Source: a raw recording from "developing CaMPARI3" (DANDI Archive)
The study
CaMPARI is a fluorescent calcium sensor that violet light converts permanently from green to red while calcium is high. Its fluorescence also dims reversibly on binding calcium, opposite in sign to GCaMP. To develop CaMPARI3, the authors expressed CaMPARI1 and candidate variants in mice with viral vectors and compared them by two-photon imaging of living visual cortex.

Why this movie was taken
It is one of many such recordings, made to compare variants. Mouse phpV7-3 (P60) received CaMPARI1 variant 7 by retro-orbital PHP.N virus; depth 130 µm by the recording's name, excitation 950 nm, during visual stimulation (type and timing not stored). Left: fluorescence. Right: same area, fall below each pixel's 85th percentile in this clip, in noise units, so dimming appears white. Clip 0-59.6 s, 150 frames, 0.4 s apart, each averaging 12 raw frames (1-1800 of 9640). Crop 172x172 of 512x512 px, enlarged 2-fold, smoothed in time and space; crop and excerpt were placed using the authors' traces, so not a random sample. Motion and bleaching are uncorrected; movement, bleaching, stray light, vessel shadows and noise mottle can also show. Scale not recorded; the picture may be rotated or mirrored.

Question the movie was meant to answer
Does this variant's fluorescence change in cortical cells during visual stimulation and, if so, where, when and in which direction?

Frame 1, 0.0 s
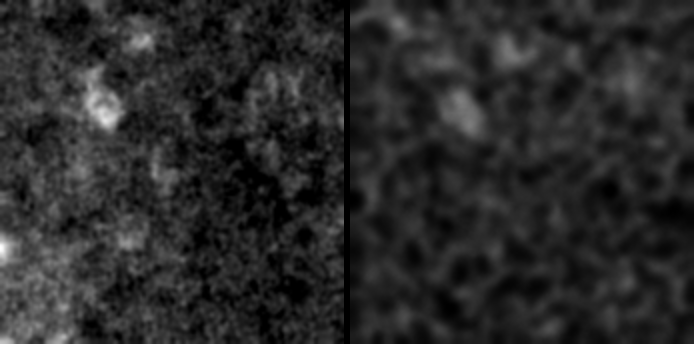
This is upper visual cortex of a living mouse, 130 µm deep and probably layer 2/3, where a blood-borne virus has made scattered cells, most likely neurons, express a CaMPARI1 variant. When a visual stimulus drives such a neuron to spike, voltage-gated channels admit calcium, which pumps and exchangers then clear. In CaMPARI, calcium-loaded calmodulin grips its partner peptide and changes the environment of the attached fluorescent protein's chromophore, dimming it reversibly; without violet light, no permanent photoconversion is expected. The experiment asks whether activity dims this variant detectably in individual cells.

At the start, one whole cell body stands out in fluorescence as an uneven ring with a darker middle, suggesting that the sensor fills the cytoplasm and is sparser in the nucleus. Another body, cut off at the border of the view, is about as bright; the remaining cells and the surrounding neuropil are fainter, from lower expression, poorer focus or more bound calcium. The ringed cell already appears as a modest patch in the dimming map, so it is somewhat below its own brighter level in this clip. Slightly raised calcium could explain that, but so could a small shift in focus, and a weaker patch lies over a neighbouring cell too. One frame cannot separate these; a calcium signal should come and go within the cell's outline.

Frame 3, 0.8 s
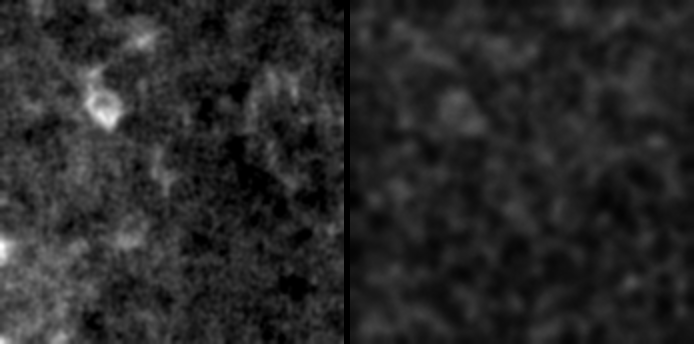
The ringed cell moves back toward its brighter, calcium-poor state: over 0.8 s its patch in the dimming map fades steadily without vanishing, while its cytoplasmic ring becomes brighter and crisper around the nucleus. If this is calcium, the cell was probably coming down from activity before the clip began, with membrane pumps, exchangers and uptake into the endoplasmic reticulum lowering free calcium, so that calmodulin lets go of its peptide and the chromophore brightens again. A decline over about a second is plausible for a cell body and a sensor that must itself release calcium.

The evidence is weak, though. The patch over the neighbouring cell fades at the same time, and so does the mottle across the neuropil, so part of the change is shared and could be tissue settling into focus or less noise after the clip's first frames. No cell shows a new dimming, so no stimulus response is visible yet.

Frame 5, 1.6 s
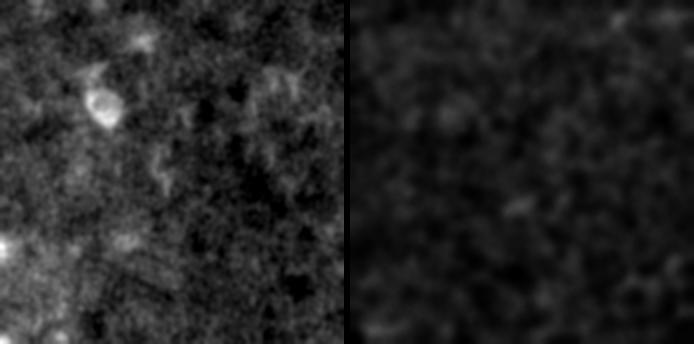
The ringed cell is now nearer its brighter level: its patch in the dimming map keeps shrinking and is barely above the surrounding mottle by 1.6 s. Falling calcium would do this, as pumps and exchangers empty the cytoplasm and calmodulin lets go of its peptide. The gain is partly its own, because the cell brightens against its immediate neuropil, while the bright process beside it and the body at the border gain no contrast.

Part of the gain is shared, however. The neuropil brightens by about 1.5% over the same 1.6 s, and the faint arc of labelled tissue on the far side brightens too. The tissue has not moved sideways by any measurable amount, and the apparent filling of the nuclear centre is within the noise, so a slight axial shift is possible but not shown. This is also the first second or two of the recording, when the instrument may still be settling.

A small dimming spot in the neuropil persists from 1.2 s, but no cell body matches it and it is hardly stronger than the mottle. No cell yet shows a convincing response.

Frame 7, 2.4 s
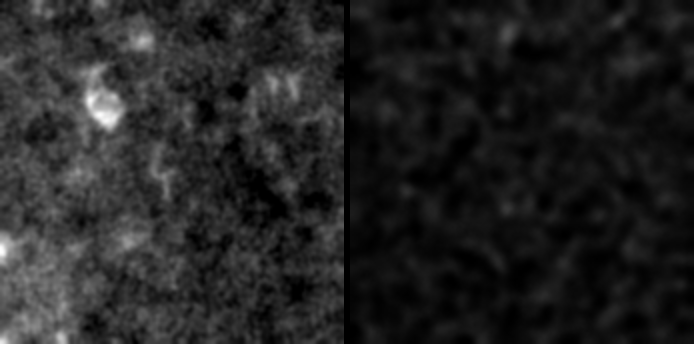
The ringed cell has nearly reached its bright state: its patch in the dimming map weakens at 2.0 s and is lost in the mottle by 2.4 s. If calcium sets this level, the cell is near rest, with little calcium entering and most of its sensor calcium-free. In cortical neurons generally, resting calcium is about 50-100 nM, and sparse firing in layer 2/3 leaves many cells there for seconds at a time.

The rise still cannot be credited to calcium alone. The neuropil's mottle darkens over the same interval, with the whole field now about 2.5% brighter than at the start, so axial settling or a start-up change in the recording probably adds to it. Bleaching alone would make the tissue lose brightness, so it does not explain this shared gain. The neuropil spot also fades without ever matching a cell, so it was probably noise. No cell dims anew, leaving a quiet baseline against which a later response could be judged.

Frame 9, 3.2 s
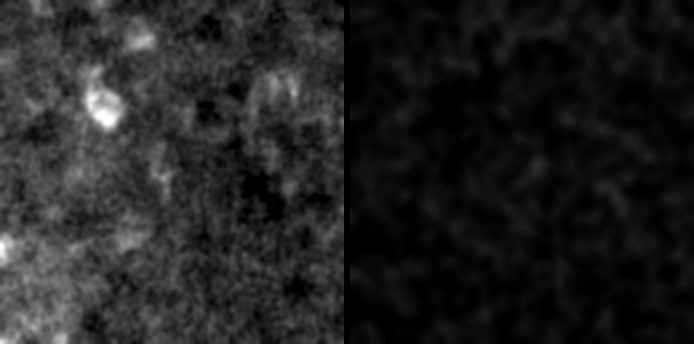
The ringed cell stays in its bright state, so any calcium entering from spikes is too little, or too brief, for this variant to report. Its cytoplasm remains bright around the nucleus, strongest at the same pole, and the dimming map is dark over its body through 3.2 s. A neuron receiving only subthreshold input would look like this, because few of its voltage-gated channels open, but a few isolated spikes could also pass unseen if the sensor is insensitive or the 0.4 s averaging dilutes them.

The map darkens a little further across cells and neuropil together, which again suggests a shared cause such as focus rather than each neuron's own calcium. The arc of labelled tissue looks slightly more continuous, as small focus changes would allow. Because the map compares each pixel with its own level across the clip, later bleaching could also make these early moments look calcium-poor, so my "near rest" reading remains provisional. No cell responds yet.

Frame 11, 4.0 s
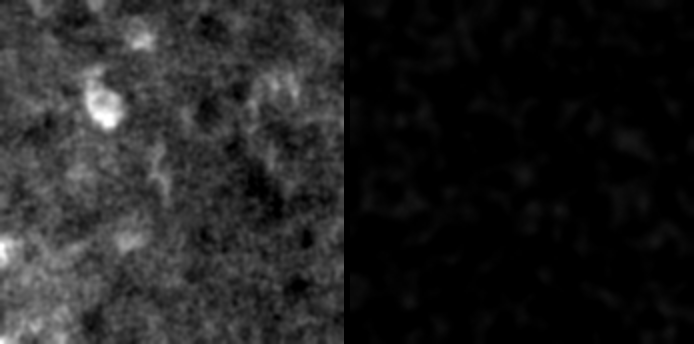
The ringed cell stays in its bright state, with no sign of the calcium entry that a strong burst of spikes would bring. The dimming map is black over its body through 4.0 s, and its neighbours show no cell-shaped dimming. Mouse visual cortical neurons generally respond only to certain orientations and positions, so the cell could be silent because the stimulus is absent or unsuited to it; without stimulus timing, these cannot be told apart.

The rest of the map darkens further, because the whole field is now about 5% brighter than at the start. A network falling quiet could do this, since neuropil axons and dendrites would lose calcium together. Sideways movement does not explain it: the tissue has stayed in register, and the cell's ring, darker nuclear centre and the labelled arc all remain. Axial settling or a start-up change at the beginning of the recording is a plainer cause. A faint streak within the arc outlasts the fading mottle, but it shortens and matches no cell body, so it is no response.

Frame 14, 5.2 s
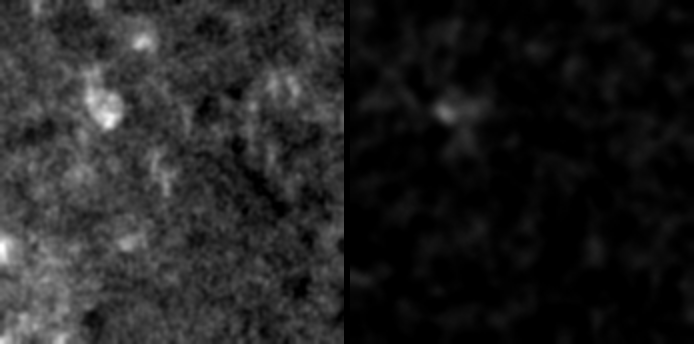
The ringed cell has begun to leave its bright state, the first dimming in this clip that could be a calcium response. A faint patch appears over its body at 4.8 s and strengthens by 5.2 s, when the cell has already lost about a quarter of its contrast against the neuropil. If the cell has fired several spikes, calcium entering through voltage-gated channels would load calmodulin and dim the chromophore, and a build-up over about 0.8 s suits repeated spiking or a slowly binding sensor; the clip's temporal smoothing may also stretch it.

The pattern is not purely cellular. The patch is strongest on one flank of the body, and weaker arms reach into the adjoining neuropil. Those could be active dendrites or nearby axons, but an axial shift could also dim one edge, and a dark, vessel-like streak elsewhere sharpens at the same time. Against a whole-field change, the field loses only about 1% and the other bright cells show no comparable patch. Calcium is plausible, still unproven; filling of the cell's outline, then recovery, would strengthen it.

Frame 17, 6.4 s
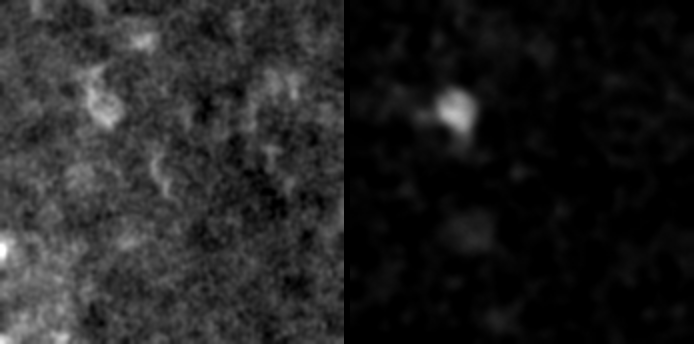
The ringed cell now dims across its whole body, which makes a calcium rise from repeated spiking the best reading so far. The patch spreads from one flank to the full outline by 6.0 s and is still strengthening at 6.4 s, when the cell has lost nearly half its contrast against the neuropil. A steady rise since 4.8 s suggests that calcium entry is outpacing pumps and exchangers, or that the sensor lags behind it. The patch also covers the nuclear centre, perhaps because cytoplasm above and below contributes light or some sensor is nuclear.

One sideways arm seen at 5.2 s fades, but a fainter arm on the opposite flank strengthens and the tail beyond the body persists. These may be dendrites or neuropil dimming with the cell, or its out-of-focus light. The tissue stays in register, so my concern about an edge shift weakens. The bright process beside the body stays visible without matching dimming; it may belong to another cell or respond less.

A second, much fainter patch emerges over the dim labelled cell below and covers most of that cell's outline by 6.4 s, as its fluorescence also falls. That is what a weaker calcium response would look like. Focus change remains possible until the cells recover.

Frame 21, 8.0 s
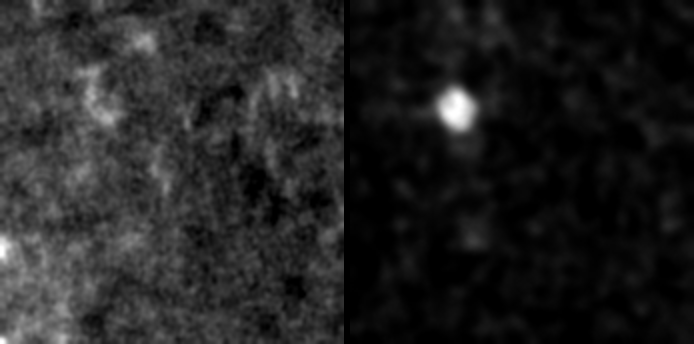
The ringed cell keeps dimming, over three seconds after onset, so if calcium is the cause, the neuron is probably still firing repeatedly. One short burst should have begun to decay by now unless this variant binds and releases calcium slowly, as the parent CaMPARI1 is known to do (PMC6202339). Apart from a near-pause around 6.8-7.2 s, the patch in the dimming map strengthens at each step and rounds up to fit the cell body, and the cell has lost about 60% of its contrast. Faint arms and a tail remain beside it; the nearby neuropil has dimmed about twice as much as the distant neuropil, perhaps from the cell's own dendrites or its out-of-focus light.

In fluorescence, the cytoplasmic ring sinks toward the neuropil level and opens on the side away from the bright process, which stays visible. That process probably belongs to another cell or holds less calcium.

The second, fainter patch weakens slightly around 7.2 s but persists over the dim cell below, which stays dimmer than its surroundings at 8.0 s. It dims while the ringed cell does, so a weaker response there is gaining support. The field as a whole loses about 1%, so some focus change or neuropil activity may contribute, but this would not pick out these cells. Recovery is still the missing test.

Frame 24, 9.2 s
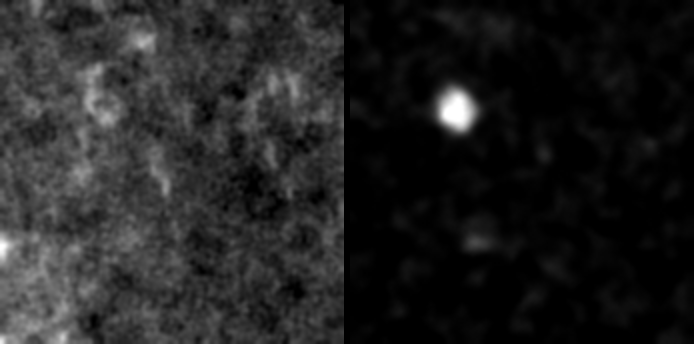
The ringed cell appears to be reaching a plateau of dimming, as expected if sustained firing brings calcium in about as fast as pumps and exchangers remove it, or if the sensor is nearly fully bound. Its patch in the dimming map strengthens a little to 8.8 s, then barely changes by 9.2 s. The map's near-white centre could hide further dimming, but the fluorescence itself also bottoms out near 8.8 s, with about two thirds of the cell's contrast against the neuropil lost.

The cell's thin rim looks more complete around a dark centre at 9.2 s, while the patch stays strong. The body is therefore still in the imaged plane, which argues against its having simply slipped out of focus. The surrounding tail and mottle fade as well, so bleaching or a field-wide change explains the dimming poorly.

The dim cell below is also at about its lowest: it has lost over a third of its own contrast, and its patch is strongest where its cytoplasm is normally brightest. No comparable stretch of unlabelled tissue dims this much for this long, so this cell is probably a second, weaker responder. Neither cell has begun to recover.

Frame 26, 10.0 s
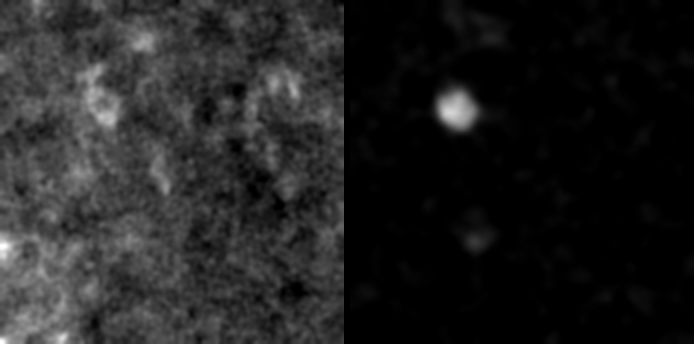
The ringed cell has started to recover, the test I was waiting for, and this strengthens the calcium reading. If calcium is responsible, its firing has probably slowed or stopped, so pumps, exchangers and uptake into the endoplasmic reticulum now outpace entry, and the sensor gives up calcium and brightens. Its patch in the dimming map starts to fade at 9.6 s and is clearly greyer, without its near-white centre, by 10.0 s, while the cytoplasmic ring grows brighter on the side away from the process.

The patch fades across the body while nearly keeping its outline, as expected from calcium falling throughout the cell rather than the cell sliding sideways, and the tissue has stayed in register. Irreversible bleaching could not produce this gain. An axial shift still could, but the bright process and the neighbour above the cell show no matching swing.

Much dimming remains, so recovery is only beginning. The dim cell below still carries its patch at 10.0 s, and its body remains sunk toward the neuropil level, so it recovers no earlier than the ringed cell. A very faint patch also lies near another bright cell, too weak to judge.

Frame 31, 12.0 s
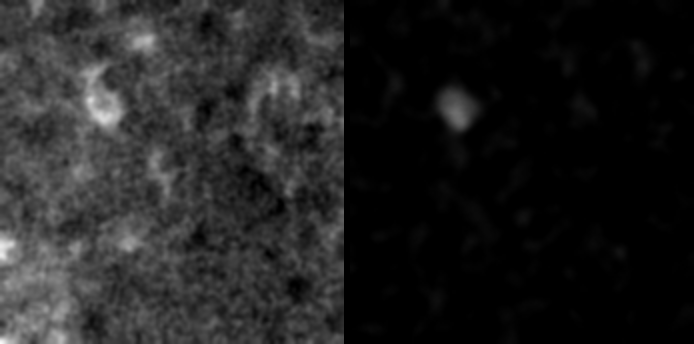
The ringed cell keeps recovering, probably because firing has slowed or stopped and calcium is being cleared faster than it enters. Its dimming patch fades at every step, more quickly until about 11.2 s and then more slowly, while its cytoplasm brightens around the nucleus; by 12.0 s about half the lost contrast has returned. A slowing return suits roughly exponential calcium clearance, but residual spiking or slow calcium release by this variant could also leave the dimming still visible.

The remaining dimming is strongest at one pole, where the cytoplasm is also bright. More sensor there would enlarge the signal without needing a local calcium difference. The bright process now looks continuous with the body, so my suggestion that it belongs to another cell is less secure.

The dim cell below recovers too: its patch has almost gone by 11.6-12.0 s, and its body, brightest along one edge, stands out from the neuropil again. A dimming that starts and ends with the ringed cell's, over its own outline, makes it a probable second responder. A brief axial shift affecting both cells is not fully excluded, but other labelled structures did not follow the same course.

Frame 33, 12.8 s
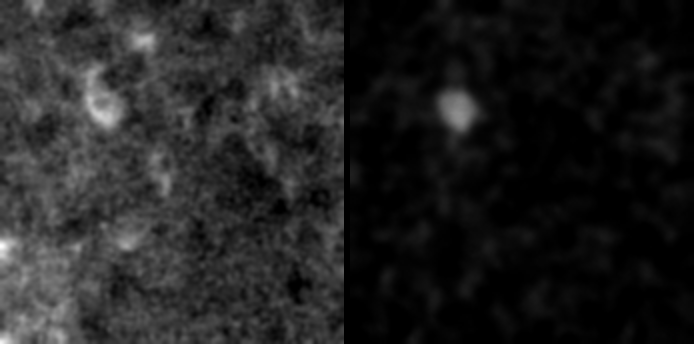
The ringed cell's recovery reverses, probably because it is spiking again and calcium entry once more exceeds clearance. Its dimming patch strengthens at 12.4 s and again at 12.8 s, while the cytoplasm dims modestly. Because the new rise starts before the first has cleared, calcium would be building on what remained. My reading of the slowing recovery as roughly exponential clearance is therefore less secure, since renewed firing may already have been offsetting it.

The dimming evens out over the body and loses its bias toward one pole, as a calcium rise throughout the cell would produce. A faint extension also appears near the bright process, possibly calcium in a dendrite, but it barely exceeds the mottle.

Part of the change is shared: the neuropil across the field dims by 1-2% at the same moment, without any sideways movement of the tissue. Calcium in many neuropil axons and dendrites could do this, as could a slight axial shift. So far the cell has dimmed only about twice as much as the neuropil around it, so a cellular response is likely but not yet secure. Without stimulus timing, a second stimulus response cannot be told from spontaneous firing.

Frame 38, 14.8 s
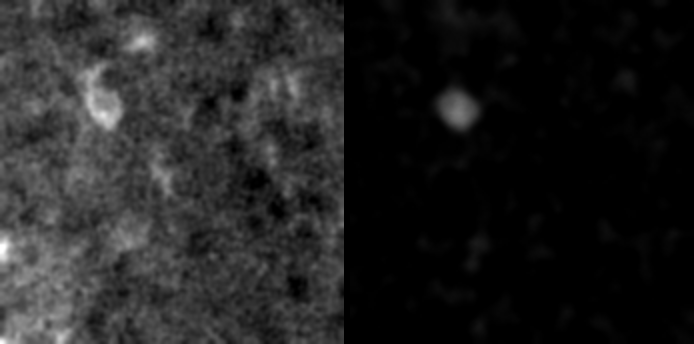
The ringed cell passes through a second, smaller peak of dimming and starts to recover, probably because a shorter or weaker bout of firing has ended and clearance again exceeds calcium entry. Its patch in the dimming map strengthens slightly to about 13.6 s, holds to 14.0 s, then fades, most clearly by 14.8 s. It never regains the near-white centre of the first episode, suggesting the cell took in less calcium this time.

Because the neuropil brightens again while the cell holds its peak, the shared change at 12.8 s cannot explain the whole second rise. A faint tail beyond the body peaks near 13.6-14.0 s and vanishes; it could be a dendrite carrying calcium or nearby neuropil. The extension near the bright process also fades, so dendritic calcium there gains no support. The dim cell below shows at most a weak, ragged dimming at the same time, which does not fill its outline, so a second response there is uncertain.

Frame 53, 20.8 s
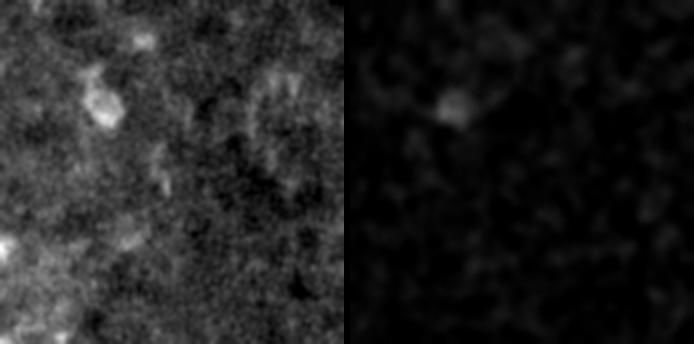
The ringed cell recovers most of the way, probably because firing has stayed low long enough for pumps and exchangers to clear most of the added calcium. Its dimming patch shrinks and fades over about four seconds until barely above the mottle by 18.8 s; at 19.6 s the cell has regained about 85% of its earlier contrast. Two dimming episodes followed by near-full return show the change is reversible, so bleaching or permanent photoconversion cannot account for it. The decline is slow for somatic calcium after a brief burst, so sparse residual spiking or slow calcium release by this variant may stretch it. The patch becomes uneven as it weakens at 16.0-16.8 s, but the tissue stays in register.

By 20.4-20.8 s the cell dims again, modestly, perhaps from a third bout of firing. The neuropil across the field dims by about 2% at the same time, and faint arms leave the body, so shared neuropil activity or a slight axial shift contributes. The cell's loss is about three times that of the surrounding neuropil, but its next course must decide.

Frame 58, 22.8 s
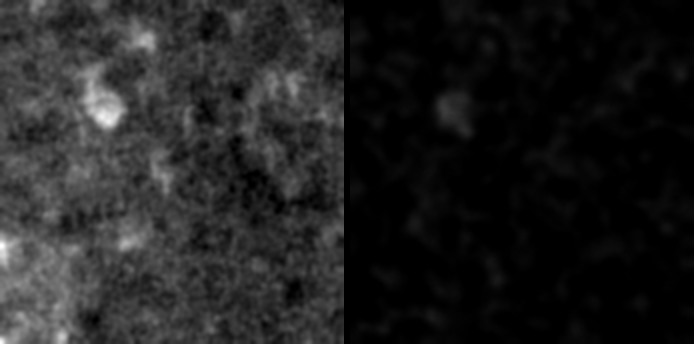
The ringed cell's third dimming is brief and small, probably because a few spikes brought in calcium that was then cleared once firing eased. Its dimming patch peaks near 21.2 s, well below the first episode, stays close to that level at 21.6 s, then fades at each step to a dim remnant by 22.8 s, while its cytoplasm brightens, most at the pole away from the bright process. At the peak the cell has lost about a sixth of its contrast against the neuropil, compared with two thirds in the first episode.

The side arms are almost gone by 21.6 s while the cell is still near its peak, so they gain no support as active dendrites. The remnant is lopsided, but a patch this faint is easily reshaped by noise, and the tissue has not moved sideways. The neuropil brightens again with the cell, so part of the apparent recovery is shared. Faint dimming over the neighbour above and in the labelled arc near 21-22 s fits that shared change and is too weak to count as a response. This third event is therefore less secure than the first.

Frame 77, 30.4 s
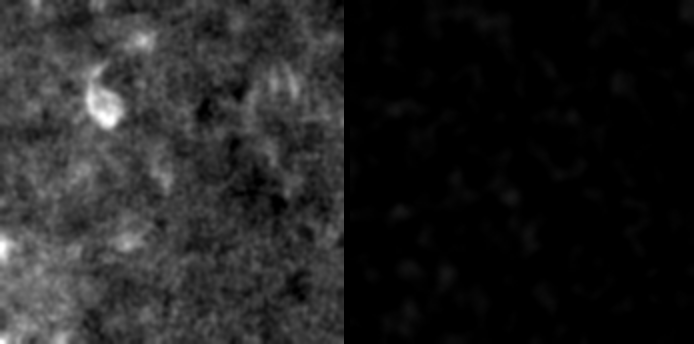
The ringed cell settles back into its bright, probably low-calcium state, as expected if firing has stayed sparse and pumps and exchangers have cleared what the third bout brought in. Its dimming patch is still just visible but uneven at 24.0 and 25.2 s, is nearly gone from 26.4 to 28.0 s, and is lost in the mottle at 30.4 s. The faint trace near 29 s comes with a slight dimming of the whole field and is too weak to count as a response.

This quiet stretch shows what the cell looks like without a response. Its ring and nuclear centre vary a little from moment to moment, no more than noise would produce, the tissue stays in register, and no strong patch appears over the body. Ordinary fluctuations therefore do not imitate the first large dimming, though a larger axial shift is not excluded by this.

The body is again about as bright as before that episode, so bleaching has been slight and the early "near rest" reading becomes more secure. No neighbouring cell responds.

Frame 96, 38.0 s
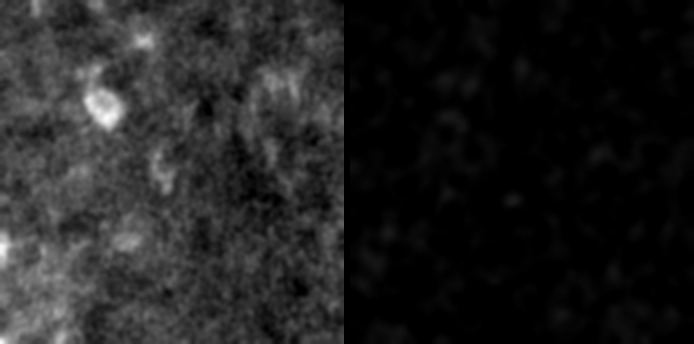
The ringed cell stays in its bright, probably low-calcium state for the whole interval, so any spiking is too sparse for this variant to report. Its cytoplasm remains bright around the nucleus, and the dimming map stays dark over its body until a faint arc crosses one edge at 38.0 s. The arc is no stronger than the mottle rising elsewhere, as the whole field dims slightly, so noise or a shared change is likelier than new calcium entry.

The three earlier dimmings began just under 8 s apart (about 4.8, 12.4 and 20.0-20.4 s), but none of similar strength has followed near 28 or 36 s. In related CaMPARI work, eight grating directions were each shown for 4 s and the set repeated five times (PMC9871923); the full length of this recording, about 321 s, would hold 40 presentations of 8 s. If stimuli came at that pace, which is only a guess, a cell tuned to orientation or direction could answer some and ignore others; adaptation or spontaneous firing would also fit. The dimmer cells below flicker in shape without a sustained change, so they add no response.

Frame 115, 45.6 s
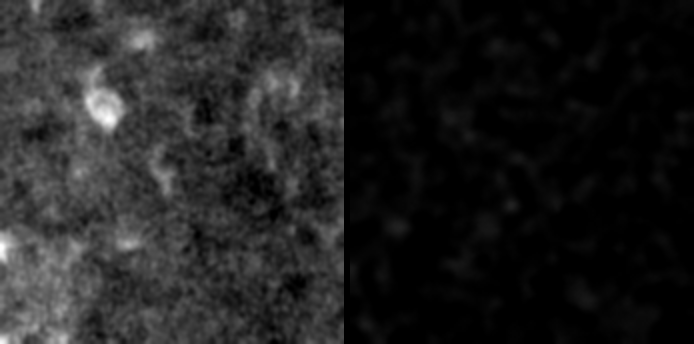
The ringed cell remains in its bright, probably low-calcium state, extending its quiet period to almost 20 s. The faint arc on its edge at 38.0 s is gone by 39.2 s, as expected of a small shift or noise, and the dimming map then stays nearly black over its body until 45.6 s. Because the cell and neuropil sit this close to their brighter levels so late in the clip, bleaching has been slight.

At 45.6 s weak dimming appears over the ringed cell, but mottle rises across the neuropil too, so this is not yet a response. A spot also falls on the upper part of the dim cell below. That cell looks like a fuller round body at 43.2-44.4 s, then shrinks to a bright crescent on its lower side. Calcium throughout its cytoplasm should dim both parts, so a slight focus shift is likelier, though a weak response cannot be excluded from one moment.

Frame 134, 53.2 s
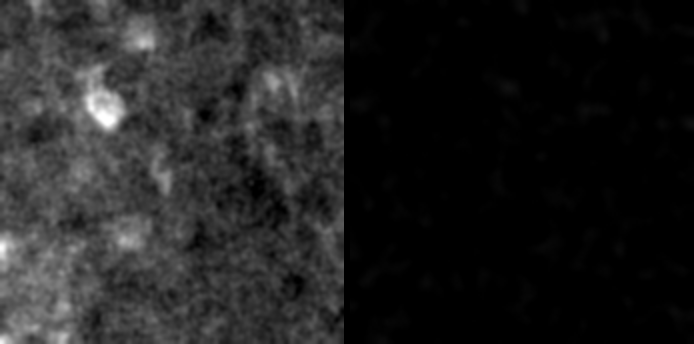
The ringed cell stays in its bright, probably low-calcium state, so the weak dimming at 45.6 s was not the start of a fourth response. It disappears by 46.8 s together with the neuropil mottle, as a brief shared shift or noise would. When mottle rises again across the tissue at 49.6 s, no patch forms over the body. The cell has now gone about 27 s without a clear dimming, longer than the whole active period from 4.8 to about 23 s. Its firing has probably become sparse, through an unsuitable or absent stimulus, adaptation or a change in the animal's state, though isolated spikes could still escape this variant.

The dim cell below regains a fuller, fainter body by 52.0-53.2 s, but its dimming spot had already gone by 46.8 s, while the cell was still partial. That mismatch further weakens a calcium response there and favours a slight focus change. Neither cell shows progressive bleaching.

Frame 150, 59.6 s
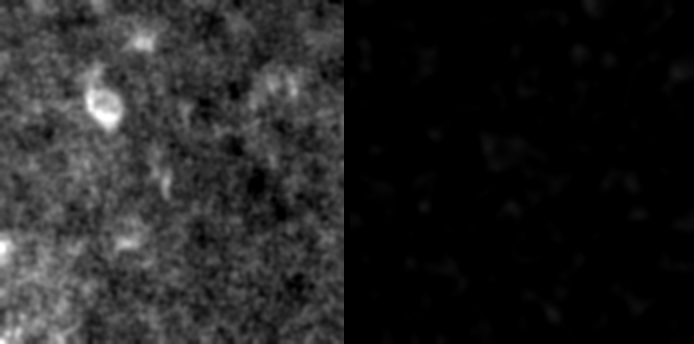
The ringed cell ends the clip in its bright, probably low-calcium state, after about 36 s without a clear response. The dimming map stays nearly black over its body, and its ring and nuclear centre change no more than noise would explain. The dim cell below shows a faint ring with a brighter lower crescent, then mostly the crescent at 59.6 s, but no cell-shaped patch accompanies this, and it too is back at full brightness. Mottle rises slightly across the tissue at the end, probably noise.

Over the minute, this variant reported one convincing responder: a strong, reversible dimming that built over about 4 s, a smaller second one and a less secure third. The dim cell below dimmed and recovered with the first of these and is a probable, weaker second responder. The direction fits calcium binding during repeated spiking, and the slow time course may reflect sustained firing, sensor kinetics or both. Without stimulus timing, visual drive cannot be separated from spontaneous activity, and the other cells' silence could mean inactivity or low sensitivity.

